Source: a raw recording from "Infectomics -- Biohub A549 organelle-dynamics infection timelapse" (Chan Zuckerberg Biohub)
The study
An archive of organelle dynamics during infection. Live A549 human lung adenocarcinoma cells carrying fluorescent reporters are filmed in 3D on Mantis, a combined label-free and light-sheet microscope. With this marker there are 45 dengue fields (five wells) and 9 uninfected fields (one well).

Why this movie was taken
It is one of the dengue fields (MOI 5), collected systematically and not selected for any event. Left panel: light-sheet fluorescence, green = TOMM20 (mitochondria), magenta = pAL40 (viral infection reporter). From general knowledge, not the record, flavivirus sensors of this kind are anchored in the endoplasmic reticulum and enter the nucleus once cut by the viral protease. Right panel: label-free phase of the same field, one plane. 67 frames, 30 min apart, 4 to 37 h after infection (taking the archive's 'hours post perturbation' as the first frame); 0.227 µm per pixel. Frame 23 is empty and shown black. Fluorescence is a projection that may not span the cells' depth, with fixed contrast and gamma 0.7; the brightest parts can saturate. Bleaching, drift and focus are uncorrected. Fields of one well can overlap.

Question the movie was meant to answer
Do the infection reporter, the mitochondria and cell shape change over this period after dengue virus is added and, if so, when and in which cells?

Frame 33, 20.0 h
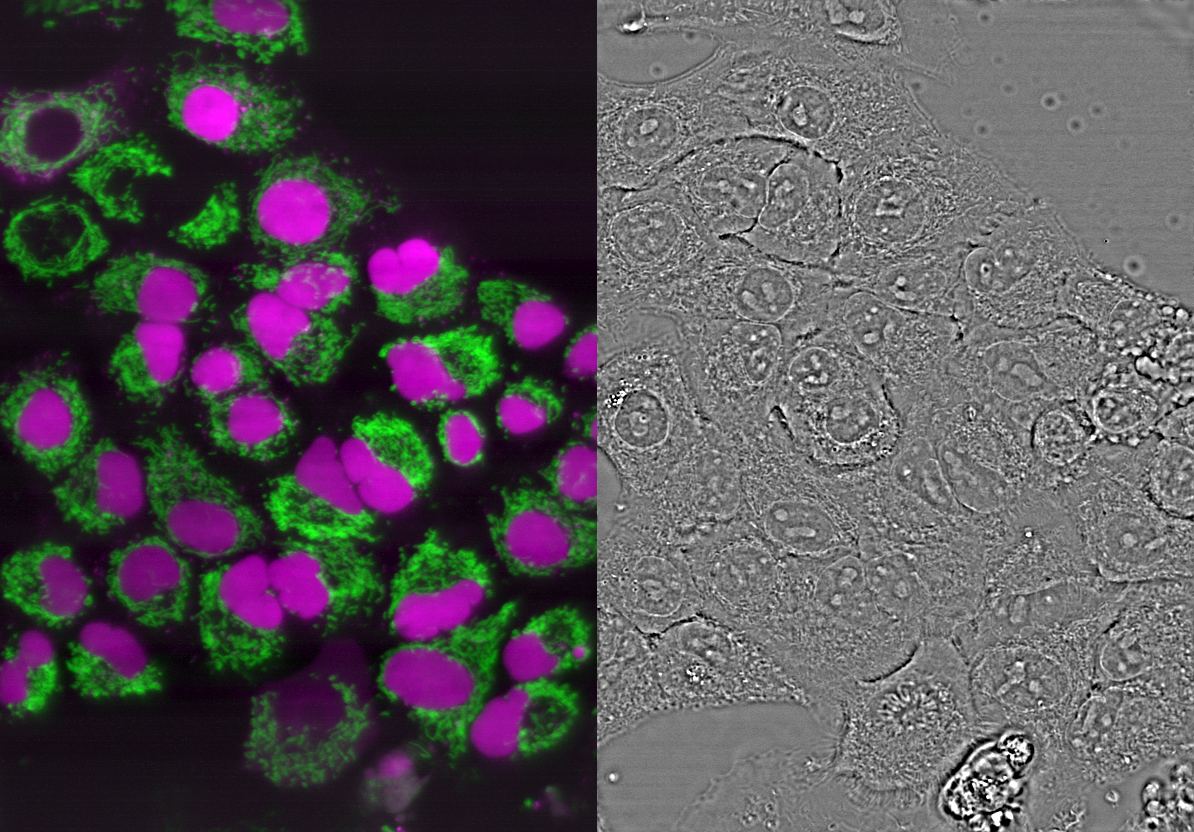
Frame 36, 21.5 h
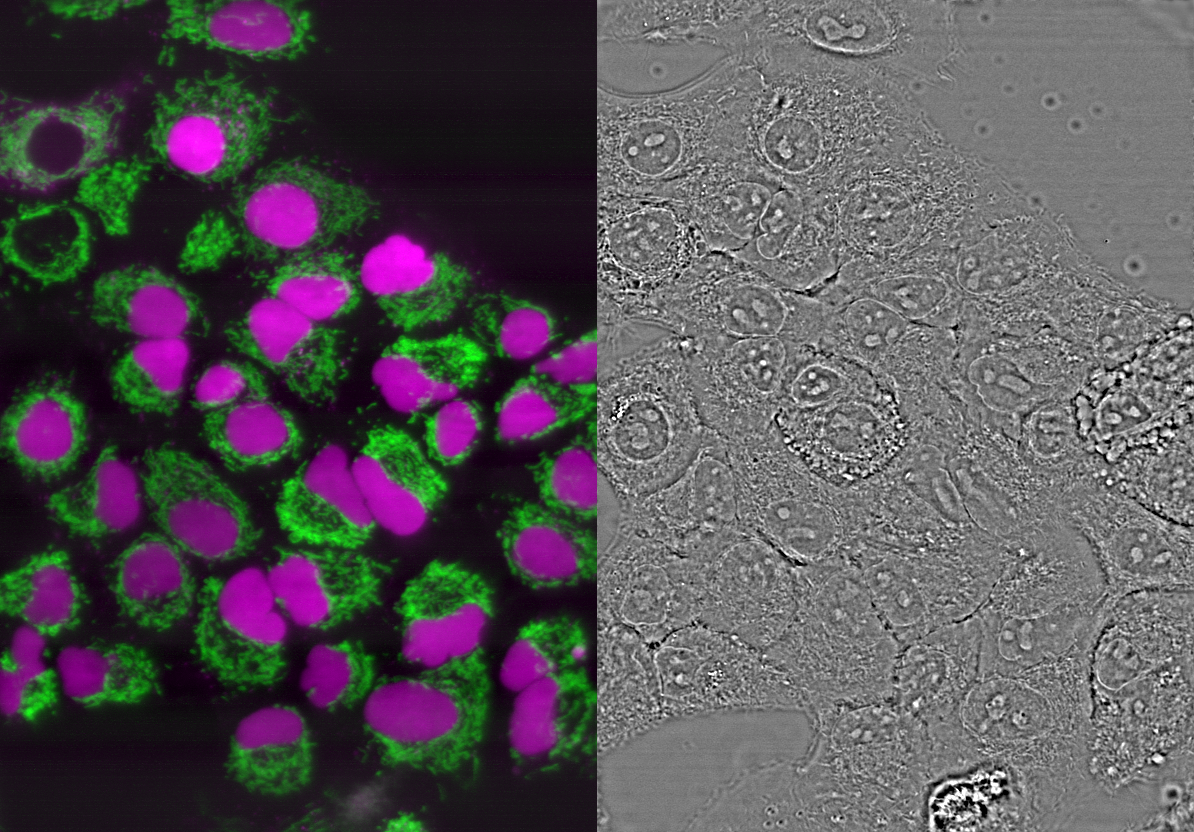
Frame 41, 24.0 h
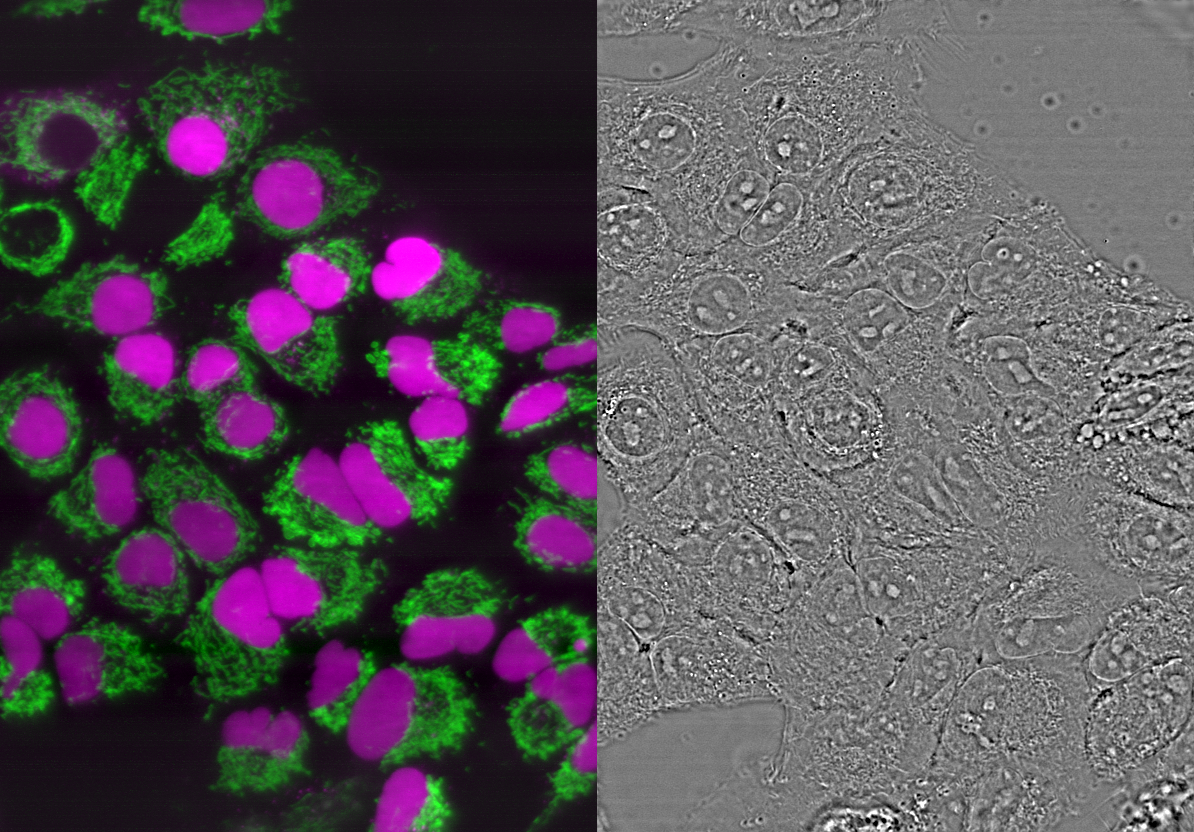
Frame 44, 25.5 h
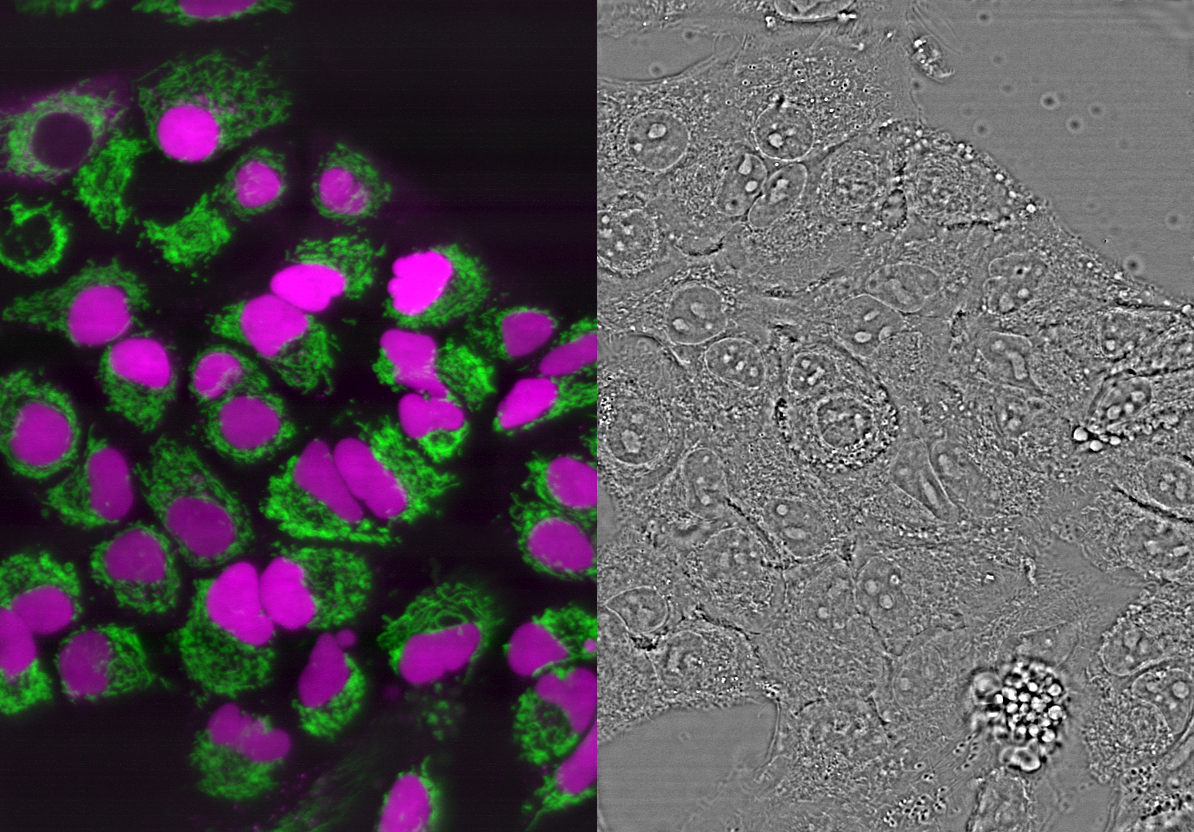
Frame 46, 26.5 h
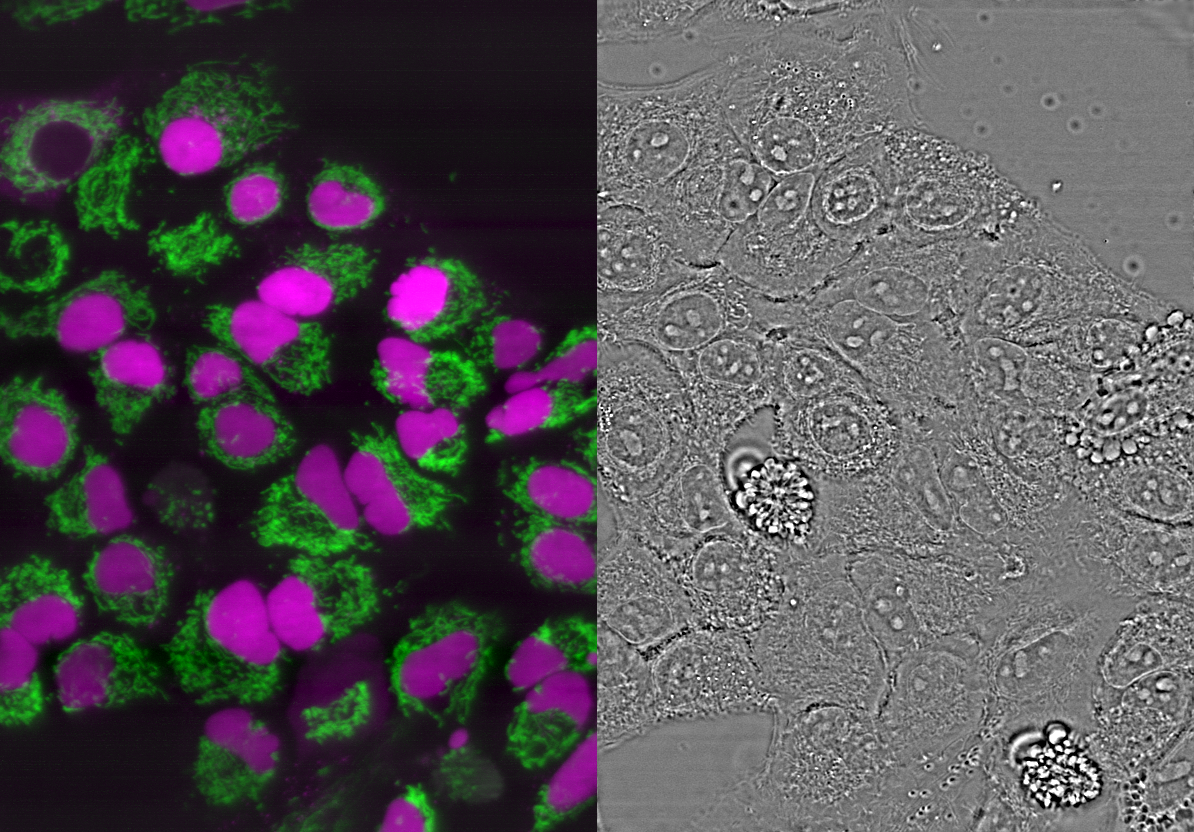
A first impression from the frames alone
Second-generation divisions are largely missing after about 20 h. Seen: mitoses are frequent from about 9 to 20 h, but after 21.5 h I can follow only two, the upper-middle cell at 25 h and one lower-middle sister at about 35 h. The oval-nucleus and central-neighbour daughters that stay in view, born at 10.5 h, do not divide again by 37 h. The 35 h divider was born near 6 h, so its cycle took about 29 h, and its sister had not divided by 37 h. Established: A549 usually doubles in roughly a day. Inference: reporter-positive cells may finish a cycle they were already committed to and then slow or stop in the next G1/S. That would qualify the summary's 'no general cycle arrest'. Crowding or light dose could do the same.

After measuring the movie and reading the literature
Cell divisions nearly stop in one dengue-treated field
In one dengue-treated field 16 cell divisions were seen in the first 16.5 hours of filming but only 2 in the next 16, while two at least equally crowded uninfected fields, both from one well, kept dividing (15 then 17).

What is missing comes first. I could not see the later halves of the other dengue wells, measure cycle length in uninfected cells, or compare a second uninfected well. No cell-cycle marker was recorded. The conclusion therefore rests on one dengue field and two uninfected fields of one well.

Dividing A549 cells are easy to recognise: the cell rounds for about an hour, its nuclear reporter disperses, and two small nuclei return. Going through every frame, I found 16 mitoses between 4 and 20.5 h, then 2: the upper-middle cell at 25 h and a lower-middle sister at 34.5 h, about 28.5 h after the division at that place. Its sister, and the paired central nuclei born at 10 h, were undivided at 37 h. A classifier trained on other movies re-found 16 of 18 events and, at its stricter setting, passed only those two late ones. The reader's observation is right. Phase is a single plane, so projection cannot have produced it.

Do uninfected cells show the same fall? By eye they do not: 15 firm mitoses in the first window and 17 in the second, including 9 in the last 8.5 h. These fields ended more covered with cells than the dengue field (0.94 and 0.98 against 0.89) and had the same light. The reader's own alternatives, crowding and light dose, are disfavoured.

Repetition in other dengue wells is not established. Raw classifier counts fall in A4 (15 to 4), slightly in B3 (9 to 6), and not in B4 (11 to 10), where mitosis continues at 24.5-26 h. Seven weak candidates after 28 h remain unresolved, and one stronger B4 candidate failed the rule. If all were real, the four dengue fields would have 9 late mitoses against 9 in two uninfected fields. One uninfected field also fell by raw classifier count (8 to 6). Uninfected cells divide in loose waves, so a shared wave could explain part, perhaps all, of the lull.

The interpretation is partly supported. Seen: mitosis in reporter-positive cells, so activation is not an immediate stop, and then few further divisions here. Untested: that infection is the cause, and that cells halt in G1/S. A G2 block, a long G1 and the death of would-be dividers remain open.

The record says nothing on division. The nearest opened paper is bulk proteomics of dengue-infected A549 cells, in which mitotic proteins, CDK4 and Ki-67 fall (PMC3966871). New here are timed division counts in living cells from one field; a daughter-specific block needs lineage tracking in all fields.

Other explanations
1. Partial synchrony after seeding, the second wave falling partly after the film ends. Not excluded; about 18% as sole cause. Uninfected fields show lulls too (other9 about 13-22 h and 24-30 h, other6 about 28-34 h), but division returns at 31-37 h; in main it hardly does, although daughters born at 6-13.5 h would be due on a cycle of about 24 h. Intermitotic times in controls were not measured.

2. Well-to-well difference (all uninfected fields are from one well). Not testable. About 8%.

3. Death of would-be dividers. Deaths rise after 25 h, but most nuclei stay visible and undivided. Contributor; about 6% as sole cause.

4. Crowding. Disfavoured: textured area at 37 h was 0.89 in main, 0.94 and 0.98 in the uninfected fields, which still divide. About 5%.

5. Light dose or medium. Disfavoured: same schedule in uninfected fields dividing at 35-37 h. About 3%.

6. Arrest in G2 or a long G1 instead of G1/S. A rival mechanism inside the best explanation, not separable without a phase marker.

7. Missed mitoses. Unlikely in main, where eye and a held-out classifier agree; possible elsewhere.

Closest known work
Nearest opened: PMC3966871, dengue virus type 2 in the same A549 line, bulk SILAC proteomics. CDK1, CDK2, CDK4, cyclin B1, Aurora A and B, PLK1, TOP2A and Ki-67 fall, and the authors suggest a block in G2/M or mitotic exit. Same: cell line, virus, direction. Differs: no live cells, division counts or timing. It also cites work finding no dengue effect on the cycle in Huh-7 or C6/36 cells and more mitoses in dengue-infected endothelial cells (neither opened), so the effect is not general.

PMC5180086 (opened): Zika in neural progenitors, reduced proliferation and abnormal mitoses by live imaging. Related virus, other cells, faulty mitosis rather than missing later divisions.

PMC9640912 (opened): dengue protease-released nuclear reporter filmed in U2OS for 20-24 h. Similar reporter type; passages found report no division counts.

PMC5826272 (not opened): single-cell RNA sequencing of dengue and Zika infected cells, a lead only.

Left as new: timed division counts in living cells, in one field, including divisions of reporter-positive cells.

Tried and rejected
- Nuclear tracking for one-to-two splits: too noisy (32 calls in main, many false).
- Raw classifier counts over time: contaminated by dying cells and not falling in main or B4.
- Reporter loss-and-return rule at low score: in main 4 of 6 late passes were not mitoses by eye, so only >=0.3 is quoted and weaker candidates elsewhere are left unresolved.
- Pooled tests across dengue wells: withdrawn, because they mixed eye and classifier counts and ignored unresolved candidates.
- Second half of B4, and all of B3 and A4, by eye: not possible.
- Segmented nuclei as cell counts in uninfected fields: unreliable.
- Intermitotic times in uninfected cells: not achieved.

